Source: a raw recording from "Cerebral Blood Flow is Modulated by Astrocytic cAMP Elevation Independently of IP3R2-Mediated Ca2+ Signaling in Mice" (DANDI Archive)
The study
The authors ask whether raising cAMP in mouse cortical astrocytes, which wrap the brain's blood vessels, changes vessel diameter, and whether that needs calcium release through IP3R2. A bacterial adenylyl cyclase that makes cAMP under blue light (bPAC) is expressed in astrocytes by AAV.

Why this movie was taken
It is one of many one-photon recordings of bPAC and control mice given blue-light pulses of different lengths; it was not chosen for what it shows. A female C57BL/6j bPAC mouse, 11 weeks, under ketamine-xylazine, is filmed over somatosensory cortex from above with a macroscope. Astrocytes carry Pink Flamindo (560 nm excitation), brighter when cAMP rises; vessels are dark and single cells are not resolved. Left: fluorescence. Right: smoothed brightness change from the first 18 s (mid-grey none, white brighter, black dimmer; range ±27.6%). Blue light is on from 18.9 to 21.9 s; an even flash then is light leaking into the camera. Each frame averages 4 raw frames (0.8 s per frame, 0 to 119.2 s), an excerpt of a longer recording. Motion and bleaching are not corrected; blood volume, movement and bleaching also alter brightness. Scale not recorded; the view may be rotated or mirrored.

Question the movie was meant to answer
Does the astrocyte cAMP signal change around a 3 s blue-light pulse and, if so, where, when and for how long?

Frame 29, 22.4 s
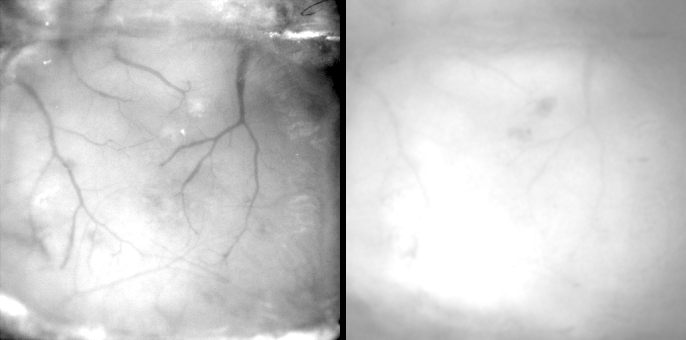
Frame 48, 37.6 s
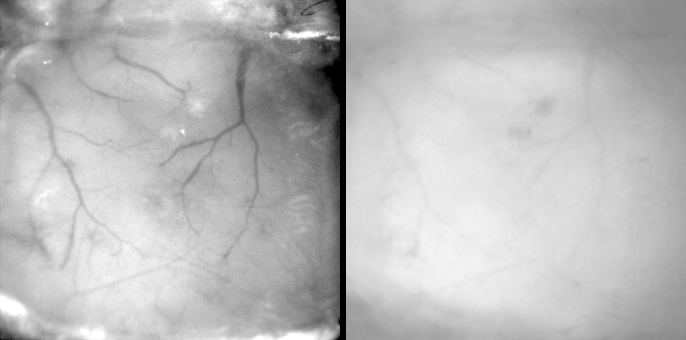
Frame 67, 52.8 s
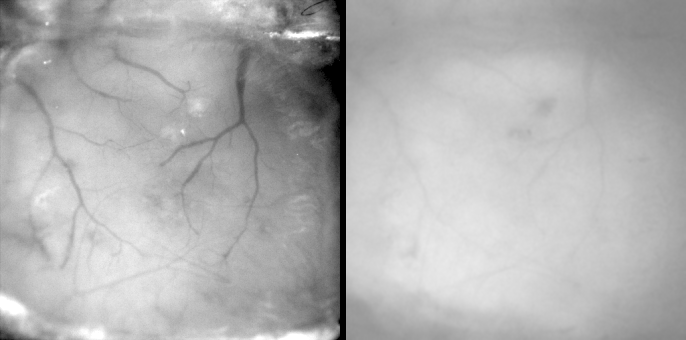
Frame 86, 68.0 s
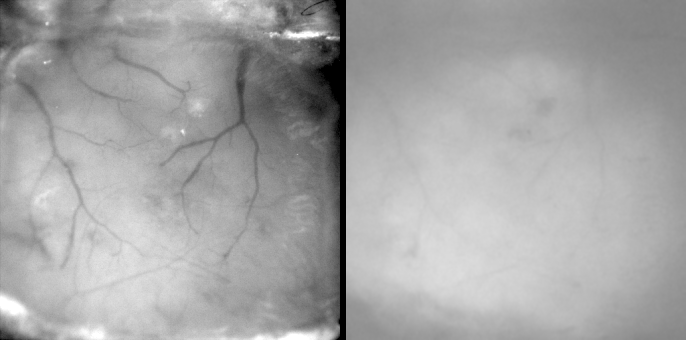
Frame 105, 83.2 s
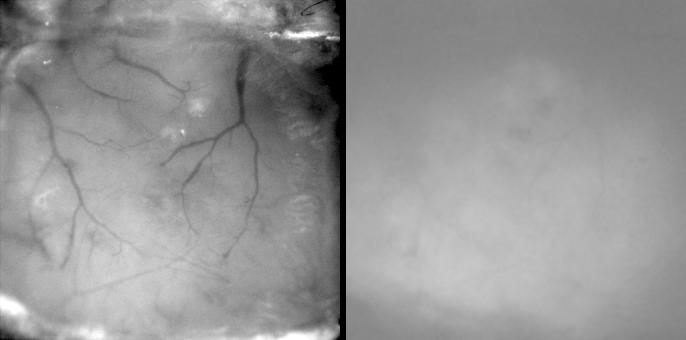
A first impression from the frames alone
The place that responds most strongly is not the place that stays elevated longest. Seen: at 22.4-23.2 s the above-range part of the map is centred near the distal branches of the oblique-trunk tree. By 108.8-119.2 s that tissue has faded close to baseline, and the strongest residue lies beneath the other tree, which was less bright early. The regional rank order therefore crosses during recovery. Inference: if the light dose alone set cAMP, and a saturated sensor turned dose into duration, the most strongly driven tissue should recover last. The crossing suggests a second spatial variable, such as regional phosphodiesterase activity, a different bPAC-to-sensor ratio or a different sensor ceiling. The duller explanation is that the early maximum includes a beam-shaped light after-effect, so the true cAMP maximum was elsewhere; the crossing should be tested using frames after about 25 s only. The earlier notes described the margin-first order but not this reversal.

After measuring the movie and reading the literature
The brightest brain patch fades first
After a flash of light makes astrocytes produce the messenger cAMP, the patch of mouse cortex whose sensor brightens most was not the patch that stayed bright longest in two of three mice (three of four recordings); why is untested, but brightness and duration probably report different things.

What cannot be tested comes first: no recording here maps the light-driven enzyme, the sensor or phosphodiesterase, blocks clearance, or moves the beam. The crossing is measured; its cause is not.

The reader saw that the tissue brightening most is not the tissue that stays bright longest. The pixels confirm it. Near the distal branches of the oblique vessel tree the signal is 26% above baseline at 27 s, against 21% beneath the vertical-trunk tree; they meet at about 100 s and end at 2% and 4%. Baseline noise of the difference is 0.09%. Regions chosen on odd frames reverse on even ones, and 59% of tile pairs with an early gap reverse.

It occurs in three of four bPAC recordings, two of three mice, and neither control. In the third mouse the brightest area lasts longest.

Processing does not explain it. The early map is clipped until 26 s, but later frames are not. The left panel crosses too, as ratio or absolute change. Averaging to 0.8 s is far shorter than the crossing, and drift correction barely moves it. The projection from above does mix depths and background light, which can set the amplitude ranking and widen decays. The excerpt ends before recovery, so final durations are unknown. A control retains under 0.2% of after-effect.

In the main mouse the 200 ms pulse, fifteen times shorter, still gives 87% of the amplitude but about half the t50 (50 v 95 s). The plateau is thus probably near the sensor's ceiling in the lower field, not at the edges. Amplitude follows resting brightness in four of four recordings, and its maximum is at the left in all three mice. 'Responds most strongly' is therefore not shown to mean 'most cAMP'; in the second crossing mouse the early gap almost vanishes under an assumed background. In the main mouse a gap remains, so part may be real.

Duration is probably the better guide to cAMP. Its map repeats between pulses in the one mouse where this could be checked (rho 0.95). The reader's second spatial variable is supported in two mice, but phosphodiesterase, enzyme expression, depth and blood volume stay open. Wider decay where the residue lies fits slower clearance, and equally a mixture of cells. Decay also triples in width with dose, against simple first-order clearance.

The nearest paper opened shows regional cAMP decay differences without peak differences in mouse heart. New here is only the crossing in cortical astrocytes, without mechanism. The source paper could not be opened. The modest lesson: peak brightness should not rank regions for cAMP in such recordings.

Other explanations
None of 1-3 can be decided here; they and the ceiling account above overlap, so figures do not sum to 1.

1. Slower clearance (phosphodiesterase) in B, main cause of the duration difference: about 25%. For: wider normalised fall in B (raw t25-t75 53 v 42 s at 3 s, 16.8 v 13.9 s at 200 ms), also in the second crossing mouse (42 v 34 s); extra delay from the longer pulse correlates with fall width (0.76). Against: simple first-order clearance predicts equal width at both doses, but width triples. Saturable clearance or mixed depths would also widen it.

2. More bPAC per sensor in B: about 35%. For: patchy, animal-specific map as AAV could give; similar light-leak fraction in A and B (14.6 v 14.4%). Against: no expression map; a higher load alone does not obviously explain the wider fall.

3. Blue-light dose alone: about 10%. Against: raw leak is slightly higher at A; in tiles leak fraction v t50 rho is only 0.32. For: the broad early recovery of the upper edge, where leak is weakest. Leak is an imperfect proxy and contains some cAMP rise.

4. Light after-effect: under 3%. A 3 s control keeps +0.16/+0.11% (A/B) at 24.8 s; A leads by about 5% until about 50 s, and also leads in the 200 ms movie.

5. Bleaching or focus drift: under 3%. Same-mouse drift differs by about 0.1%.

6. Blood volume: about 10% as main cause; it may shift the crossing. Vessel contrast stays raised on the right (0.0527 to 0.0583) but not the left (0.0435 to 0.0439); this could be real vessel change or the surround's brightness. The two cannot be separated.

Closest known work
Nearest: PMC9858506 (opened): whole-heart cAMP imaging; no regional difference in maximum response, but slower decay at the base in female hearts, tied to phosphodiesterase. Same: peak does not predict regional decay. Differs: heart, FRET ratio, receptor stimulus, tested mechanism; no rank crossing in the passages read. Left as new: a crossing in cortical astrocytes under bPAC in 2 of 3 mice, without a mechanism.

PMC5544736 (opened): Pink Flamindo with bPAC in HeLa cells; amplitude and duration depend on blue-light duration; no tissue map.

PMC8522238 (opened): bPAC/PACmn in neurons; longer pulses give larger, longer currents, and amplitude can saturate; no spatial comparison.

PMC6981284 (opened): Pink Flamindo in cortical astrocytes; cell-to-cell heterogeneity of response to noradrenaline, not regional decay. It reports that resting sensor brightness did not correlate with relative amplitude (two-photon, single cells), which differs from the correlation here.

PMC12554215 (opened for keywords): DdPAC in cortical astrocytes; no relevant passage.

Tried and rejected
Beam-shaped after-effect: rejected. Motion and drift: rejected. Selection of regions: odd/even split and all tile pairs; the automatic split also reports 'crossings' in both controls (about 0.2%, bleaching) and a trivial one in 16130221 (2.88 v 2.96), which are not counted. Ratio map or smoothing: rejected with the left panel; in the 200 ms movie 2% of A's left-panel samples after 27 s are clipped.

Against the reading: 16130221 has no crossing; whole-field amplitude and t50 correlate positively; the lower-field inversion is -0.58 in the main movie with drift correction and 72 of 78 tiles but only -0.29 without, -0.32 at 200 ms, -0.63 in 16130235 and +0.68 in 16130221. In 16130235 an assumed offset of 3000 nearly abolishes the early gap (32.0 v 30.9%) and moves the crossing to 74 s, so that mouse's amplitude ranking depends on unknown background. Leak maxima are not all lower-left: one control has them centre-right or lower-right.

Leak as a dose map: weak. Vessel contrast: inconclusive. A check stopped on an error, rerun as a check.

